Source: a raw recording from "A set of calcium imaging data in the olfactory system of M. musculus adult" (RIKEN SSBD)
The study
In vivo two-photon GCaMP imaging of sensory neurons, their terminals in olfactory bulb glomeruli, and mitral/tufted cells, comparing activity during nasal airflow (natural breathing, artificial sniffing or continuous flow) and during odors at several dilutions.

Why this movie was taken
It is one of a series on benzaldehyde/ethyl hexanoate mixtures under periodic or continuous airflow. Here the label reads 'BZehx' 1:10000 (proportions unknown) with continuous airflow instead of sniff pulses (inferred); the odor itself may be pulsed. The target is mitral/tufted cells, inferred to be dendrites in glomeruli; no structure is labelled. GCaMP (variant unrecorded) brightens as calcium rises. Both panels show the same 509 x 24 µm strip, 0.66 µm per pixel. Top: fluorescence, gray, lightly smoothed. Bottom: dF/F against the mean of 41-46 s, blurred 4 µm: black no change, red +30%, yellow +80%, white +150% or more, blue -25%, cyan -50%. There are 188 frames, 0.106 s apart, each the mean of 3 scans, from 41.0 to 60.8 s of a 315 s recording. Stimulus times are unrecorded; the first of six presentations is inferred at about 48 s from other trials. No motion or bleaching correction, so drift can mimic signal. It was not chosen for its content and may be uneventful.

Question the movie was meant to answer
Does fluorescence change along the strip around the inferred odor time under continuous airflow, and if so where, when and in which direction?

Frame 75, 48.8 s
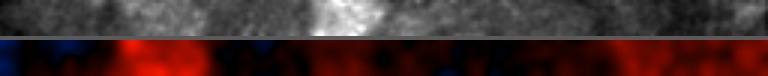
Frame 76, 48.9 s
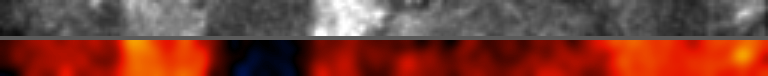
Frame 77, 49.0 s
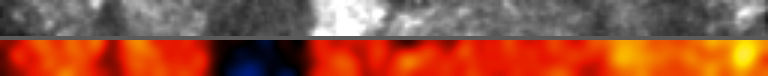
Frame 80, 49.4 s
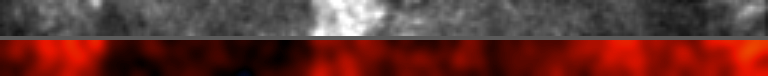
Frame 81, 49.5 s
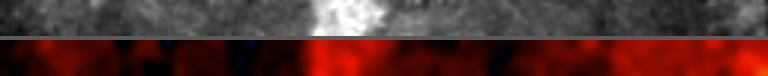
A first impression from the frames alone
Two excitation waves about 0.55-0.7 s apart under supposedly continuous airflow. Seen: every responding domain rises at 48.8-49.2 s, falls, then rises again more weakly at 49.5-49.8 s with nearly the same map. Companion periodic-flow recordings, cited in the summary, had a sniff interval near 0.6 s and also two peaks. Established: continuous flow should remove sniff pulsing of odor input. Inference: something still paces the output cells, such as residual breathing, a pulsed odor valve, or a bulb-intrinsic cycle of inhibition and release. The first two are technical or peripheral; a circuit rhythm that outlasts the sniff would be the novel reading.

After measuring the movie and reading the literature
Two odor waves probably follow the stimulus clock
With air reportedly blowing steadily through a mouse's nose, the smell centre's output tissue lit up twice about 0.6 s apart, at nearly the same moments as in two sniffed recordings, which points to timed odor delivery rather than a brain rhythm, although the odor timing was not recorded.

The cause could not be tested: no odor, valve, pressure or breathing trace exists, and only one continuous-airflow presentation is available. What follows about cause is inference.

The two waves themselves are real. In the continuous-airflow movie, 4 of 6 responding regions of the olfactory bulb output layer rise, dip and rise again: the end stretch at 49.12 and 49.73 s, broad tissue at 49.14 and 49.76 s, the far end at 49.13 and 49.73 s, and the first domain at 48.98 and 49.68 s. The second wave has nearly the map of the first (r 0.93), and the median rise at its onset, 4.24 SD, exceeds the maximum of 1.97 SD elsewhere. Motion is at most 0.1 display pixel. Averaging three scans per frame blurs timing but cannot make a double peak. The first reader's 'every domain' is too wide: the dense patch dips weakly and the leftmost patch's rebound is within its own fluctuation.

Stimulus pacing is the likeliest cause. Both periodic companions show a 0.600 s rhythm with nearly the same phase relative to recording start, which suggests that rig and recording share a trigger. In 3 of 6 regions both continuous-flow waves fall within 0.04 s of that clock, and the end stretch's response starts and ends at matching times in all three movies. Outside the odor window the continuous movie shows no 0.6 s rhythm (best R2 0.09). Two timed odor puffs explain this most simply; the record itself says the odor may be pulsed.

Several measurements weaken this. Three regions miss the clock, the dense patch by up to 0.18 s; second waves match in only 7 of 12 comparisons against 11 of 12 for first waves. The matching regions are correlated with one another, so they are little more than one test. Intervals in the four clear regions are 0.03-0.06 s longer than in the companions, and the end stretch's second wave is relatively weaker (0.56 against 0.83). I therefore put rig-timed stimulation at about 75%, residual breathing or pump pulsation at 10%, an intrinsic circuit cycle at 6-7% and an onset-offset response at 5%.

Output cells following odor pulses at near-constant flow is established in mouse (PMC9145232), and continuous clean flow gave no slow rhythm in rat (PMC3027679). The probable source, Iwata and colleagues 2017, was not openly available; only the file name suggests that these traces are plotted there. Nothing new is established. A single long odor step under continuous flow would decide.

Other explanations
1. Residual breathing or pump pulsation in the nose, revealed only by odor, about 10%. For: odor can amplify a small flow modulation. Against: no common rhythm before or after odor; left patch correlates -0.19 and -0.30 with end and far; free breathing has no reason to keep the rig's clock. A modulation below detection without odor cannot be excluded.

2. Bulb-intrinsic inhibition and release, or a reset oscillation, about 7%. For: weaker wave 2, slightly longer intervals, interval differing between regions (D1 0.70, others 0.60), and undershoot after odor (end -14%, dense -12%; but also present in the periodic movies). Against: it must match the rig's interval and phase in three regions; spontaneous activity is slower (0.9-1.1 Hz in most regions); no third wave at 50.2-50.5 s, though a damped cycle could stop after two.

3. Onset plus offset response to one long pulse, about 5%. For: wave 2 peaks shortly before the final fall. Against: wave maps nearly alike (0.93); not tested with a known pulse length.

4. Motion, focus, flicker or display artefact, about 1%. Each main-movie frame averages 3 scans (0.106 s), which blurs timing but cannot create a 0.6 s double peak; the strip is a single scanned field rather than a stack projection (inference). The clip was cut around the first presentation, so the excerpt limits the count to one but does not create the dip. Clipping can distort the dense patch's gray trace.

5. Mislabelled periodic trial, under 1%. The 1.67 Hz band holds 0.02-0.11 of the power in the main movie, against 0.79-0.88 in six of seven regions (left patch 0.55, 0.40) of the periodic movies.

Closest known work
PMC9145232 (opened, passages read), the nearest: mouse mitral/tufted cells follow odor pulses at 2 Hz and above with total flow held roughly constant; coupling exceeded that for constant odor in 17/32 cell-odor pairs at 2 Hz. Same: pulse-locked output without flow pulses, if the odor here was pulsed. Differs: electrophysiology, natural breathing rather than imposed continuous flow (inferred from its recorded respiration), measured odor traces. Left as new: nothing established here.

PMC3027679 (opened, passages read): in rat, continuous deodorized nasal flow gave no slow LFP rhythm, and it cites mitral cells adopting continuous firing. Same: no airflow-locked rhythm outside odor. Differs: rat, LFP and units, continuous flow tested without odor.

PMC7378796 (opened, passages read): GCaMP6f resolves sniff-locking in mitral/tufted cells with a 75-100 ms delay. No continuous flow in the passages read.

PMC6597857 (opened, keyword passages only): artificial-inhalation imaging; the passages did not address this case.

PMC12506969 (opened, passages read): cites the likely source paper for mechanosensory phase coding.

PMC13330860 (opened, passages read): human bulb theta aligned by a sniff; nearest to the circuit-rhythm reading, but human LFP, 2-8 Hz.

PMC8127944 (abstract only): plume dynamics structure mitral/tufted activity.

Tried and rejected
- Residual 0.6 s rhythm in the continuous movie: none (R2 at most 0.09 in 6 regions); the same fit finds R2 0.74-0.93 in the periodic movies except the left patch (0.54, 0.29).
- Clock match in all regions: not upheld; 3 of 6.
- 'Every responding domain': not upheld; 4 of 6 clear.
- A shared breathing rhythm: not found.
- Motion, repeated frames: rejected. Clipping matters for the dense patch.
- Not possible: sensory-terminal input, further continuous trials, stimulus traces. Deconvolution not attempted: GCaMP variant unrecorded, display nonlinear.

